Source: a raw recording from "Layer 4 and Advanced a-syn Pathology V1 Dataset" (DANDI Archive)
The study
Alpha-synuclein preformed fibrils, which seed Lewy-like aggregates, were injected into mouse primary visual cortex (V1). Neuronal calcium was then imaged in vivo, to follow layer 4 activity 3-6 months after injection and, in a different mouse line, activity at an advanced stage of pathology.

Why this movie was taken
It is one recording of many, a visual stimulation run (labelled DG, read as drifting gratings) in live Scnn1a-Cre:GCaMP8s mouse 1303, 3 months after injection. The file does not say whether this mouse got fibrils or was a control, and stimulus times are not stored. Two-photon imaging of GCaMP8s, targeted mainly to layer 4 excitatory neurons; it brightens when they fire and does not label aggregates. Left: fluorescence, fixed contrast. Right: same field, dF/F against each pixel's 30th percentile in this clip, 0% (black) to +69% (white); fine speckle is noise, embossed edges are tissue motion. The clip is a 59.6 s excerpt (raw frames 183-782 of 1500), 4 raw frames averaged per frame, about 0.4 s apart. Frames were rigidly aligned (largest shift 9 px) and smoothed; bleaching was not corrected. Scale not recorded; the picture may be rotated or mirrored.

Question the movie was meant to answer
Which labelled neurons, if any, change in calcium signal during the run, when and where? Nobody chose it for what it shows, so it may be uneventful.

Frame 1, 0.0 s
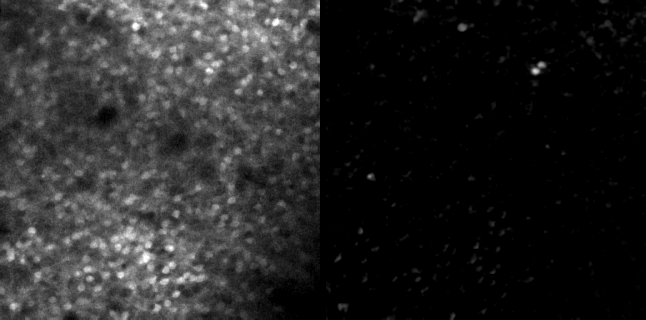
Layer 4 excitatory neurons of mouse V1 fill this field, hundreds of small, closely packed cell bodies carrying GCaMP8s. Layer 4 is the main target of visual input from the thalamus. Its cells combine that drive with input from their neighbours and local inhibition, and in mouse V1 many are known to respond selectively to a grating's orientation or direction. When a cell fires, calcium enters through voltage-gated channels and binds the sensor, so a brighter soma reports recent spiking, smoothed over a fraction of a second. The run asks which cells the gratings recruit, and the wider study asks whether alpha-synuclein pathology alters that recruitment; this mouse's treatment is unknown.

At the start, the population is mostly near its baseline. Two touching somata stand well above theirs, and a third cell nearer the field's edge and a fainter one on the opposite side are more weakly raised, so firing is sparse. The neighbouring pair may share input, but one frame cannot show that, nor whether their calcium is rising or falling. Steady brightness in the two cell-rich zones probably reflects expression and focus as much as activity. The round dark gaps are probably blood vessels, which exclude the sensor. Faint crescents in the dense cluster fit tissue motion better than firing.

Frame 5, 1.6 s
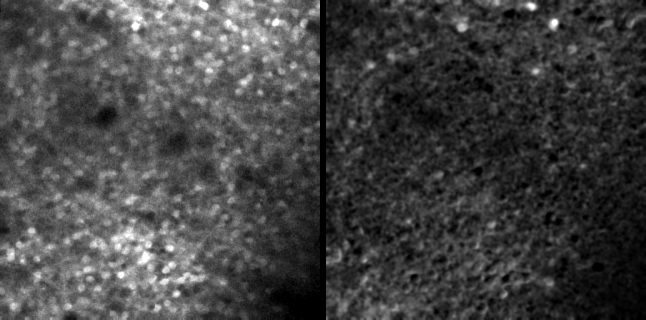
The layer 4 network is shifting from sparse firing toward broader activation. From 0.8 s a diffuse GCaMP8s rise spreads across most of the field and keeps building to 1.6 s, mostly between and around the somata. This is probably neuropil, the summed calcium of many dendrites and axons, as expected if shared drive arrives. A grating could supply it, but so could arousal or movement, and stimulus times are missing. Stray screen light fits less well, since it would add equally everywhere and the dimmest corner barely rises. A large focus shift is also unlikely, because the pattern of somata is almost unchanged; the embossing in the dense cluster is only a slight sideways shift.

Individual neurons follow their own courses. One member of the touching pair falls back by 0.8 s while its partner fades more slowly, so their firing is not locked together. Near the upper edge, one cell climbs from 0.8 s and another jumps up only at 1.6 s. A cell above the dense cluster rises at 0.8 s and then weakens. Most somata do not stand out from the diffuse rise, so strong recruitment remains selective.

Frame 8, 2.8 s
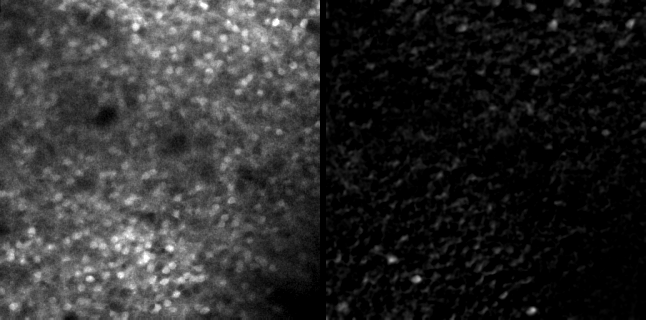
The diffuse calcium signal across layer 4 subsides while a few individual neurons become active, so the population returns to sparse firing. The shared rise is still present at 2.0 s, weakens by 2.4 s and drops almost everywhere by 2.8 s. Neuropil activity fading as common drive ends is the likeliest account, with GCaMP8s decay smoothing the fall. The embossed edges at 2.8 s come from a slight sideways shift, which cannot lower the average brightness of the field, and the pattern of somata holds, so a large focus shift is unlikely.

Several somata run against this fall, which makes real firing more likely. In the dense cluster, one neuron begins rising at 2.0 s and stays bright from 2.4 s; a neighbour follows, clearest at 2.8 s, and a third near the lower edge is up from 2.4 s. Near the upper edge, the cell that jumped at 1.6 s fades as another, closer to the corner, becomes distinct. This staggered turnover suggests different inputs or tuning, though without stimulus times neither can be assigned.

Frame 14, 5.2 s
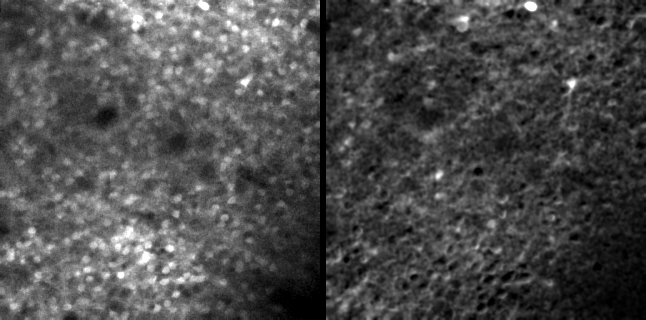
Layer 4 falls nearly silent, then enters a second, stronger wave of activity. The neurons that lit up in the dense cluster lose their calcium signal by about 3.2-3.6 s, and by 4.0 s almost the whole population sits at or below baseline. At 4.8 s diffuse GCaMP8s fluorescence rises abruptly across most of the field and strengthens by 5.2 s. Many soma-sized spots stay dark within it, so the rise lies largely between cell bodies. This again favours neuropil; the embossing of the dense cluster is a slight sideways shift, too small to create a rise in average brightness.

A few neurons respond much more strongly. One at the upper edge flares by 4.8 s, followed by a nearby touching pair at 5.2 s. Another brightens along with a thin process, probably a dendrite. A central neuron begins earlier, faintly by 4.0 s, so it may precede the shared drive. Broad input with sparse spiking would fit a grating or arousal; the timing cannot decide.

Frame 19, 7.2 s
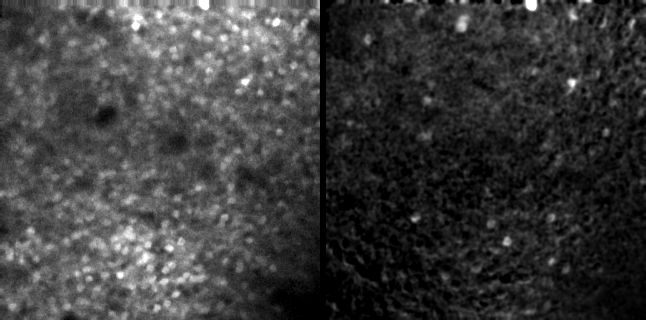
The second layer 4 wave is ebbing, and firing passes from cell to cell instead of stopping everywhere together. The diffuse GCaMP8s signal declines unevenly from 5.6 s. By 7.2 s about half of the rise remains across the field, with the dense cluster closest to baseline. Fading shared neuropil drive fits this gradual decline. Brain motion blurs somata at 6.8 s and displaces the dense cluster at 7.2 s, so the dark spots there exaggerate the loss.

The central neuron fades by 6.4 s, while its close neighbour peaks at about 5.6 s and then fades. In the dense cluster, two adjacent somata rise faintly at 6.0 s, peak at 6.4 s and are lost by 6.8 s. A neuron at the cluster's border then flares at 6.8 s and is already weaker at 7.2 s, when another stands out farther along that border. Such brief transients suggest short spike bursts.

The upper-edge neuron stays bright throughout, suggesting repeated firing, though edge padding distorts it at 7.2 s. The cell with the process dims and rebrightens; renewed firing or a focus shift could explain that.

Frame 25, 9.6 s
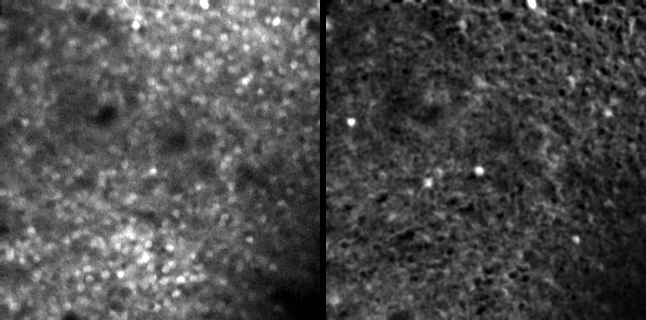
Layer 4 hands activity to a new small set of neurons as the previous set goes quiet. The border and cluster neurons active at 7.2 s lose their calcium signal by 8.0 s. The cell with the process and the upper touching pair hold theirs until 8.4 s, then weaken. Meanwhile one neuron switches on at 7.6 s and remains bright to 9.6 s. A second, central to the field, appears at 8.4 s and strengthens by 8.8 s, and a nearby third emerges about 9.2 s. The prolonged signals suggest repeated spiking, and the staggered onsets argue against one common trigger.

The diffuse signal climbs again from about 8.0 s and by 8.4-9.6 s is as strong as at the height of the second wave. Somata smear at 9.2 s, so the brain is moving and the dark spots then are displaced cells, not silenced ones. Smearing moves fluorescence around without adding any, so it cannot explain the higher average brightness; a third neuropil rise is likely. The mouse may have moved; in other mouse V1 work, locomotion increases the visual responses of pyramidal neurons [PMC5030095], but that link is only a guess here.

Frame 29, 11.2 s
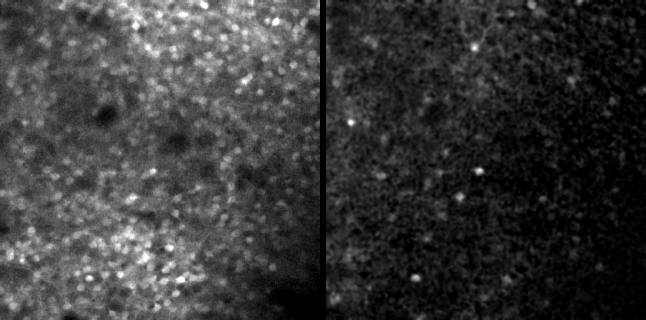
Layer 4 settles back toward sparse firing as a bout of brain movement ends, while a few neurons stay active or switch on. The diffuse GCaMP8s rise is highest at about 10.0 s, persists to 10.4 s, then falls through 10.8 s to less than half by 11.2 s, most completely on the side away from the long-active edge neuron. Motion peaks at 10.4-10.8 s and somata are sharp again by 11.2 s. Movement-linked arousal could have driven both, though the diffuse signal is already at its height before this motion.

The edge neuron and the central neuron keep their calcium throughout, and their dimming at 10.4-10.8 s is probably displacement. The third cell fades after 9.6 s. A dense-cluster neuron flares at 10.0 s, peaks near 10.4 s and then declines, as after a short burst. Another cell appears faintly at 10.8 s and is bright by 11.2 s along with two thin processes, probably dendrites, so calcium seems raised in its arbor too. A neuron beside the central one lights up only at 11.2 s. These onsets during the diffuse fall favour cell-specific drive.

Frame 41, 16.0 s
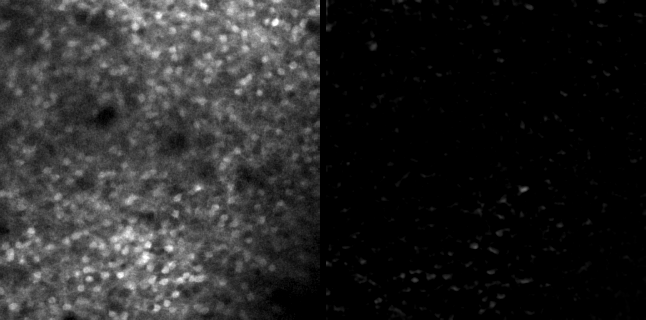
Layer 4 falls back to near silence as the sparse set of active neurons drops out one by one. The edge neuron and the cell with processes have weakened by 12.0 s and are almost gone by 14.4 s. Of the central pair, one fades by 12.8 s while its neighbour lasts until about 13.6 s. A neuron below the process-bearing cell becomes active by 12.0 s and outlasts it, fading by 14.4 s. The spread of endings suggests each cell's drive stops separately, with GCaMP8s decay smoothing the falls.

A weak diffuse rise, probably neuropil, favours the dense cluster at 13.6-14.4 s. One cluster neuron stands out at 14.4 s, then dims; the same cell flared at 2.4-2.8, 6.4 and 10.4 s, so it is being recruited about every 4 s. By 16.0 s nearly the whole field is at or below baseline, but a small neuron beyond the central pair has brightened.

The brain is essentially still through this interval. Faint embossing at 12.0-12.8 and 15.2 s is only a slight residual shift, and somata stay sharp, so both the weak rise and the final quiet are probably real changes in activity.

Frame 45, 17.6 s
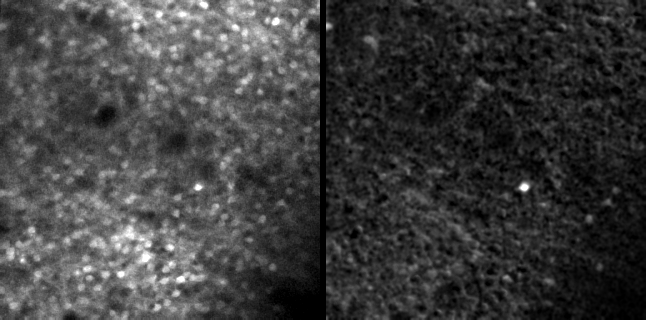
One layer 4 neuron now dominates the field while most of its neighbours stay quiet. The small cell that had begun brightening at 16.0 s jumps by 16.4 s and holds at or near the top of the dF/F range through 17.6 s, also standing out in raw fluorescence. A single short burst would probably have begun to decay by then, so repeated spiking is likely, though the display ceiling could hide changes in rate. Its isolation fits narrow tuning or strong private input.

A few other neurons join only weakly. One near the dim corner is clearest at 16.4 s and fades, another between it and the dominant cell peaks at 16.8 s, and two on the opposite side are faintly raised until 17.2 s.

Diffuse GCaMP8s signal returns abruptly at 16.4 s, stronger toward the dense cluster, and is higher still at 17.6 s. Somata stay sharp and keep their pattern throughout, so renewed neuropil activity is the likely cause, not a focus shift. Diffuse rises have now peaked near 1.6, 5.2, 10.0, 14.0 and 17.6 s, about 4 s apart on average, as repeated grating presentations could produce.

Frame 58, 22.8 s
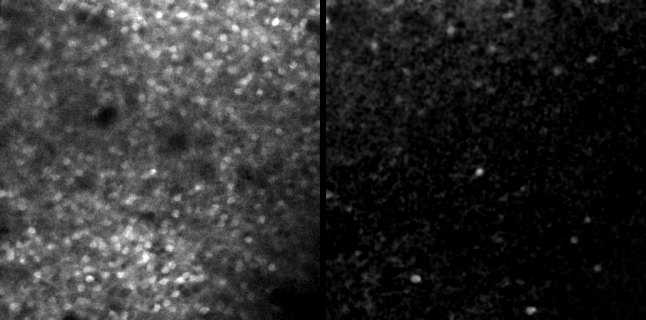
Activity in layer 4 passes from the one dominant neuron to a scattered, changing set. The dominant cell's calcium falls by 19.2 s, rises again at 20.0 s and is gone by 22.8 s, so its sustained firing probably broke into a second, smaller burst. The diffuse signal stays low at 20.0 s, so a focus change alone explains the rebound less well.

Two distant neurons, one in the dense cluster, flare at 18.4 s and have largely faded by 19.2 s. The cluster cell is up again at 22.4-22.8 s. Counting its earlier flares, it has now fired near 2.8, 6.4, 10.4, 14.4, 18.4 and 22.4 s, a steady 4 s spacing that suggests a response on every stimulus cycle. Four others, two of them close neighbours, peak around 21.2-22.0 s. One outlasts the rest, suggesting sustained or renewed drive.

Diffuse GCaMP8s signal rises from 20.4 s to a peak at 21.6 s with thin, probably dendritic processes, suggesting shared neuropil drive. It falls sharply at 22.4 s and ebbs unevenly to 22.8 s. Brief blur at 21.6 s roughens that peak, but somata are sharp during the fall, so fading drive is its likely cause. The rises keep recurring about every 4 s, which fits gratings, although without stimulus times that remains an inference.

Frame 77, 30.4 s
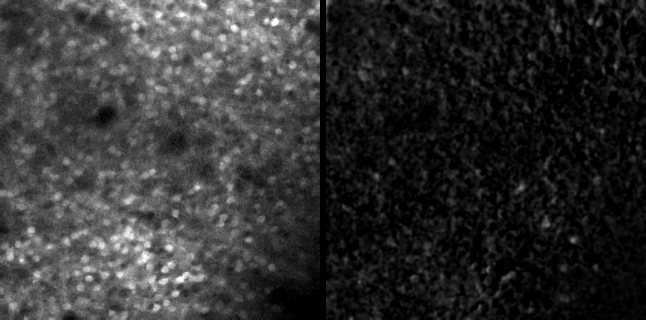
Layer 4 goes quiet, passes activity to two upper neurons, falls near-silent again, then recruits a different small group. The dense-cluster and lower-edge neurons bright at 22.8 s lose their calcium by 24.0 s, while the central one fades more gradually. A neuron near the upper edge is already active at 24.0 s and stays bright through 26.4 s, so repeated spiking is likely. A second, faint at 24.0 s, flares by 25.2 s, decays to 28.0 s, then stays modestly raised at 28.4-29.6 s, so it probably fires more than once. The upper-edge cell is down by 28.0 s.

By 29.2 s three neurons on the side toward the dim corner have risen. One sits where the neuron that dominated at 16.4-18.4 s lay, and another was bright at 21.2-22.0 s, so both are probably recruited again; all are weaker by 30.4 s.

Diffuse GCaMP8s signal returns around the dense cluster at 25.2-26.4 s and at 26.8 s brightens a patch near the field's centre. It collapses at 27.2 s and spreads more widely at 29.2 s, weighted to the side away from the dim corner. Somata hold their pattern through both rises, so modest neuropil drive is plausible, and its changing location argues against one focus shift.

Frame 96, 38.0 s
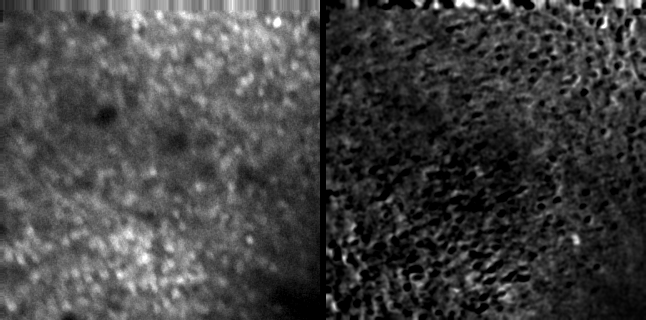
Layer 4 falls almost silent, then recruits two successive small sets of neurons before strong brain movement obscures the population. By 31.6 s the three recently active cells have lost most of their calcium, and the field is quietest at 31.2-32.4 s. Diffuse signal then starts up in the dense cluster at 32.8-33.2 s and at 33.6 s jumps across the whole field, falling by half within 0.4 s. Somata are sharp during this pulse and few stand out, so it is probably brief, shared neuropil drive.

As the pulse fades, one neuron on the side toward the dim corner flares strongly at 34.0-34.8 s, with weaker company near the upper edge and in the dense cluster. It dims by 35.6 s and is almost gone by 36.8 s, fitting a short burst and GCaMP8s decay. A different set is then active: several neurons near the upper edge, one at the opposite side and two near the dim corner. One of this last pair was also active at 30.4 s, so it is recruited again; it peaks at 37.2 s and still stands out at 38.0 s, despite the motion.

The field's average brightness rises again to 38.0 s. Smearing spreads soma signal into the gaps but cannot raise that average, so some real diffuse activity is likely, and movement-linked arousal could contribute. The dark spots are probably displaced cells, not silenced ones.

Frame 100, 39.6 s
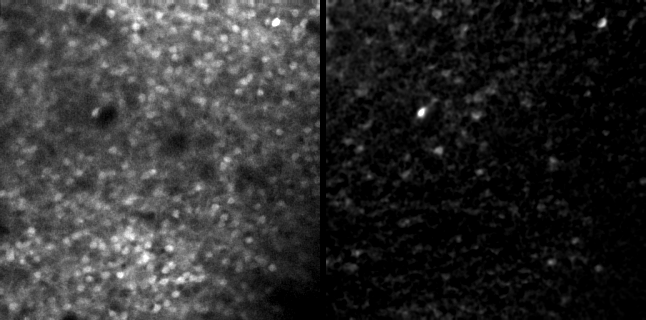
Layer 4 loses its broad activity as the movement bout ends, and a neuron beside the large vessel becomes the strongest responder. Its calcium is faint at 38.8 s, clear by 39.2 s and near the display ceiling at 39.6 s, with a short process, probably a dendrite, also lit. Its rise against the population's fall makes real firing likely. A cell just below it rises more weakly from 39.2 s. The upper-edge neuron stays raised from 38.8 s, while a central neuron clear at 38.4 s and the recurrent cell near the dim corner both fade, so these cells do not share one time course.

The diffuse GCaMP8s rise persists at 38.4-38.8 s, when somata are sharper and most dark spots have gone. That strengthens the case for shared neuropil drive and confirms those spots as displacement. Motion returns at 39.2 s as the diffuse signal collapses to baseline by 39.6 s; fading drive and GCaMP8s decay could contribute, but so could a focus change.

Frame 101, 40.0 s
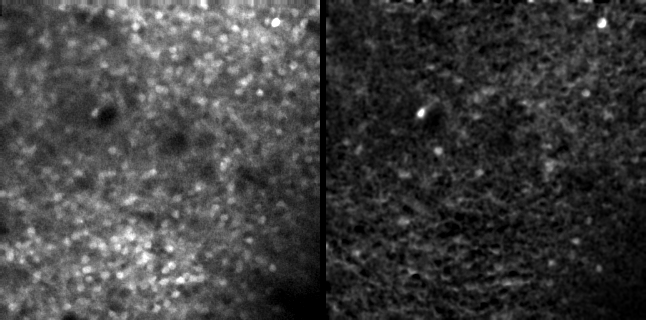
Layer 4 regains its diffuse calcium signal within one 0.4 s step, while the few neurons already active keep firing or decay only slowly. The GCaMP8s rise covers most of the field and adds least fluorescence in the dim corner, where little sensor is present, which argues for tissue signal over stray screen light. Somata are sharp at both 39.6 and 40.0 s and their pattern does not change, so a focus shift and recovery is a weak explanation; the embossing in the dense cluster is a slight sideways shift. Renewed neuropil drive is more likely, and similarly abrupt rises have occurred earlier while the brain was still, as at 33.6 s. It would also mean the fall to 39.6 s was partly a real loss of drive.

The upper-edge neuron strengthens, suggesting further spiking. The cell beside the large vessel stays bright but slightly reduced, as its calcium may be starting to clear, and the neuron just below it holds its signal. Between the upper-edge neuron and the field's middle, a round soma that was barely raised becomes distinct. It probably has just fired, though one frame leaves that provisional.

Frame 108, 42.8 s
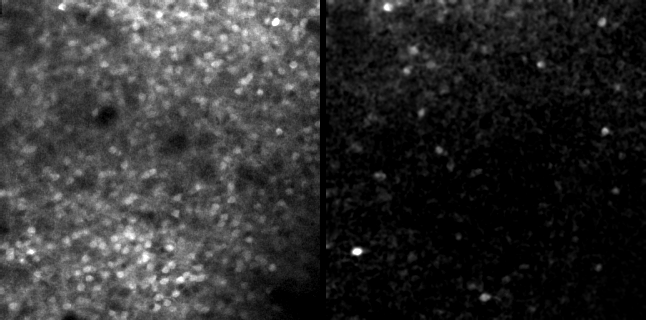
Layer 4 hands firing from the vessel-side neuron to a new, scattered set as its diffuse activity ebbs. That neuron's calcium declines from 41.6 s and is low by 42.8 s, a gradual fall that fits spiking ending and GCaMP8s clearing. Above it, two neighbouring cells are clear by 40.8 s, but one fades by 41.6 s while the other lasts past 42.0 s, so they probably do not share one burst.

A neuron in the dense cluster, on the side away from the dim corner, is bright by 41.6 s and stays near the display ceiling, suggesting repeated spiking. Another at the upper edge and one toward the opposite side rise at 42.4 s, and two more stand out only at 42.8 s. The soma provisional at 40.0 s remains visible to 42.4 s, supporting real firing.

Motion peaks at 40.4 s. The diffuse signal drops sharply at 42.8 s from the field's middle through the dense cluster. With little embossing, falling neuropil drive is plausible, though a focus shift could steepen it.

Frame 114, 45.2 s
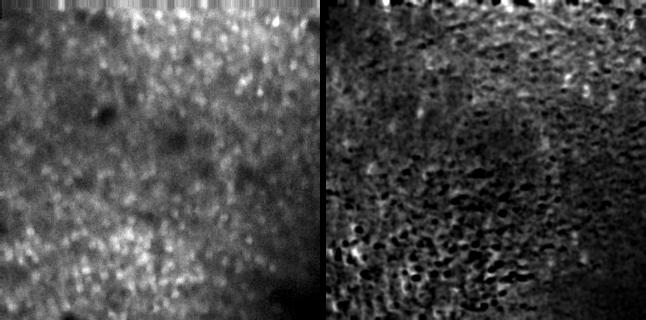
Layer 4 dips to near silence at 43.2 s, then recruits a new small set of neurons before brain movement obscures it. The dense-cluster neuron stays bright through 44.4 s, consistent with repeated spiking, and weakens by 44.8 s. Two cells already active on the upper half fade at different times, one by 43.6 s and the other by 44.4 s.

By 44.0 s two nearby neurons on the side above the dim corner are distinct together, as is another close to the upper corner. The pair weakens by 44.8 s, but the corner cell strengthens at 44.4 s and stays bright, so its firing probably lasts longer. A further cell below them rises by 44.4 s and remains at 44.8 s with hazy signal around it, possibly from nearby dendrites.

The diffuse rise at 44.0 s, when somata are fairly sharp, fits modest neuropil drive. Its stronger return at 44.8-45.2 s accompanies smearing, so movement-linked arousal is only a guess. Dark spots at 45.2 s are displaced cells, and the cluster neuron's fate there is unreadable.

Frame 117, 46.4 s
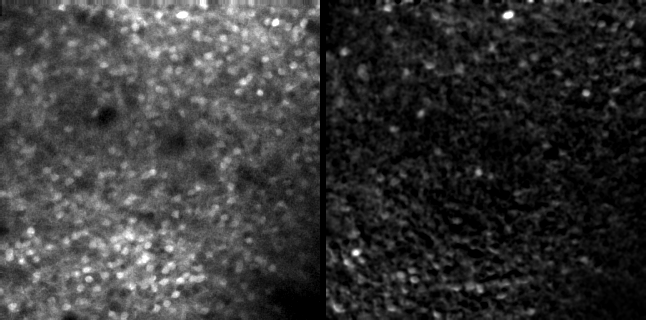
Layer 4 moves back toward sparse firing after the movement bout ends, leaving a few widely separated neurons active. The dark spots persist at 45.6 s but largely vanish once somata sharpen at 46.0 s, confirming displaced rather than silenced cells. Diffuse GCaMP8s signal outlasts the motion: most of the rise is still present in the sharp frame at 46.0 s, and it falls by about half only at 46.4 s. The earlier rise was therefore not just smeared soma signal, and fading neuropil drive is the likely reason it ends.

An upper-edge neuron is already bright, though smeared, at 45.6 s and stays near the display ceiling through 46.4 s, so sustained spiking is likely. A cell on the side above the dim corner seems raised throughout the motion, then dims slightly after 46.0 s. A central neuron clear at 46.0 s weakens sooner, as after a short burst. On the dense cluster's far side, a neuron raised during the motion strengthens by 46.4 s; it lies where the bright cluster cell of 41.6-44.8 s lay, so that cell is probably still firing. Their opposing courses favour cell-specific drive over one shared focus change.

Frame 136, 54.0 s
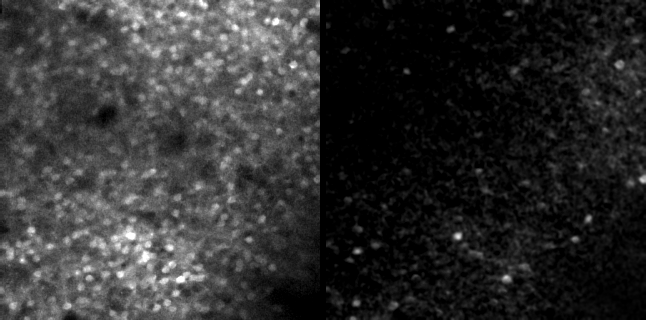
Layer 4 first recruits a loose group of neurons around the large vessel, then activity shifts toward the dim-corner side. At 47.6 s diffuse GCaMP8s is almost absent, yet several vessel-side neurons are already distinct. They strengthen by 48.8 s, along with a central cell and one in the dense cluster, so their spiking does not need a strong diffuse rise. Most weaken by 50.4 s. The upper-edge neuron stays near the ceiling until about 51.6 s and fades by 52.8 s, suggesting seconds of repeated firing.

At 51.6 s a different set is up, strongest near the dim corner, with another at the cluster's upper border that holds to 54.0 s. The 48.8 s cluster cell dims by 51.6-52.4 s and brightens again at 54.0 s, probably re-recruited.

Diffuse signal starts beside the dim corner at 51.6 s, sweeps the whole field in a brief pulse at 52.0 s and is mostly gone by 52.4 s. A second, local rise then brightens the tissue above the dim corner, strongest at 53.6 s and fading at 54.0 s, with two bright somata, while the opposite side falls below baseline. Somata keep their pattern throughout, so regional neuropil drive fits better than a tilted focus shift.

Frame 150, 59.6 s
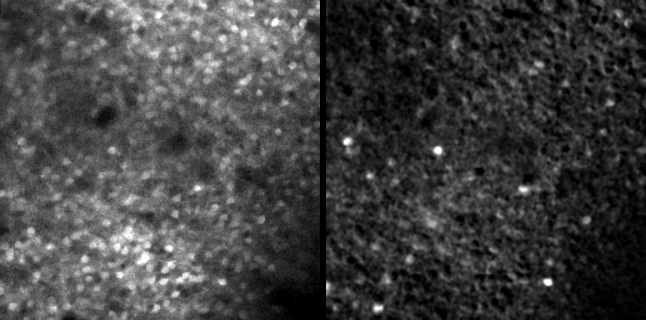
Layer 4 falls to its quietest state of the clip, then enters a renewed wave with a new set of neurons. The earlier active cells weaken by 54.8 s, when one near the lower edge is briefly distinct, and by 56.0 s almost the whole population is at or below baseline. Somata stay sharp there, so low activity is the likely cause.

Diffuse GCaMP8s signal returns in the dense cluster by 56.8 s, spreads toward the dim-corner side at 57.2-57.6 s, dips at 58.0 s, then builds across the field to 59.6 s. This spread while the brain is still favours rising neuropil drive.

By 57.2 s a neuron beside the cluster flares; it dims at 58.8 s and rebrightens at 59.6 s, possibly firing again. A central cell and its elongated process, probably a dendrite, are also raised; it lies where the neuron that dominated at 16.4-18.4 s lay, so that cell is probably recruited again. One vessel-side neuron climbs from faint at 57.6 s to near the ceiling at 59.6 s, suggesting continued spiking, and another jumps at the end. The embossing at 59.2-59.6 s is a slight sideways shift with somata still sharp, so individual dark spots are unreliable but the diffuse level is not.

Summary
Layer 4 excitatory neurons combine thalamic input with local excitation and inhibition. In this clip most somata stay near baseline while small, changing sets fire. At 0.0 s a touching pair and a few other cells stand out, and by 9.6 s a different set is active. One neuron dominates at 16.4-17.6 s, and scattered sets take over by 22.8 s and 42.8 s. A vessel-side cell climbs to near the display ceiling by 59.6 s. Some GCaMP8s transients pass within about a second, fitting short bursts; others last several seconds, suggesting repeated spiking.

Diffuse signal, probably neuropil from many dendrites and axons, rises and falls about every 4 s throughout, by roughly 10% of mean fluorescence on average. It is strongest near 1.6, 5.2, 10.0 and 45 s, and some rises cover only part of the field. Near-silence falls at about 4.0, 16.0, 32, 43.2 and 56.0 s. Real brain motion near 9, 10.4, 38, 39, 40.4 and 45 s creates dark spots and embossing, but hardly changes average brightness. Elsewhere somata stay sharp and keep their pattern, so focus shifts are unlikely to explain most of the rhythm.

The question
The movie answers this partly. Individual labelled neurons clearly change their calcium, throughout the field and at staggered times. The best evidence comes from sharp frames in which bright somata rise against a low background: 16.4-17.6 s (the dominant neuron), 22.8 s (central and dense-cluster cells), 42.8 s (widely separated cells) and 46.4 s (the upper-edge cell). The 4 s rhythm points to the gratings: it keeps nearly the same phase all through the clip, appears in four other grating runs of this dataset and is absent from the one spontaneous run compared, though that came from another mouse. Without stimulus times this remains an inference, and no cell can be given an orientation. With treatment unknown and no aggregate label, nothing here bears on alpha-synuclein pathology.

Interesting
1. One dense-cluster neuron flares near 2.8, 6.4, 10.4, 14.4, 18.4 and 22.4 s, and again, less regularly and mostly weaker, later. It peaks roughly a second after the diffuse signal, so it may respond late or to stimulus offset. I am confident of the spacing, not the cause. Other cells, such as the dominant one and a central one, return only on some cycles, as selective tuning would predict. Aligning traces to grating times, and grey-screen runs in this mouse, would test it.

2. Diffuse activity and somatic firing partly separate: vessel-side cells are active at 47.6 s with almost no diffuse signal, and the field-wide pulse at 33.6 s recruits few strong somata. In layer 2/3 of mouse V1, neuropil responds to gratings more reliably than neighbouring somata [PMC5519560]; something similar may hold here. Confidence is moderate. A static red marker and locomotion or pupil records would help.

3. Neighbours can decouple: the touching pair fades at different rates at 0.8 s, and one member's position is active alone at 42.8 s. They may differ in input or tuning. Confidence is moderate; neuropil-corrected traces and tuning curves would test it.

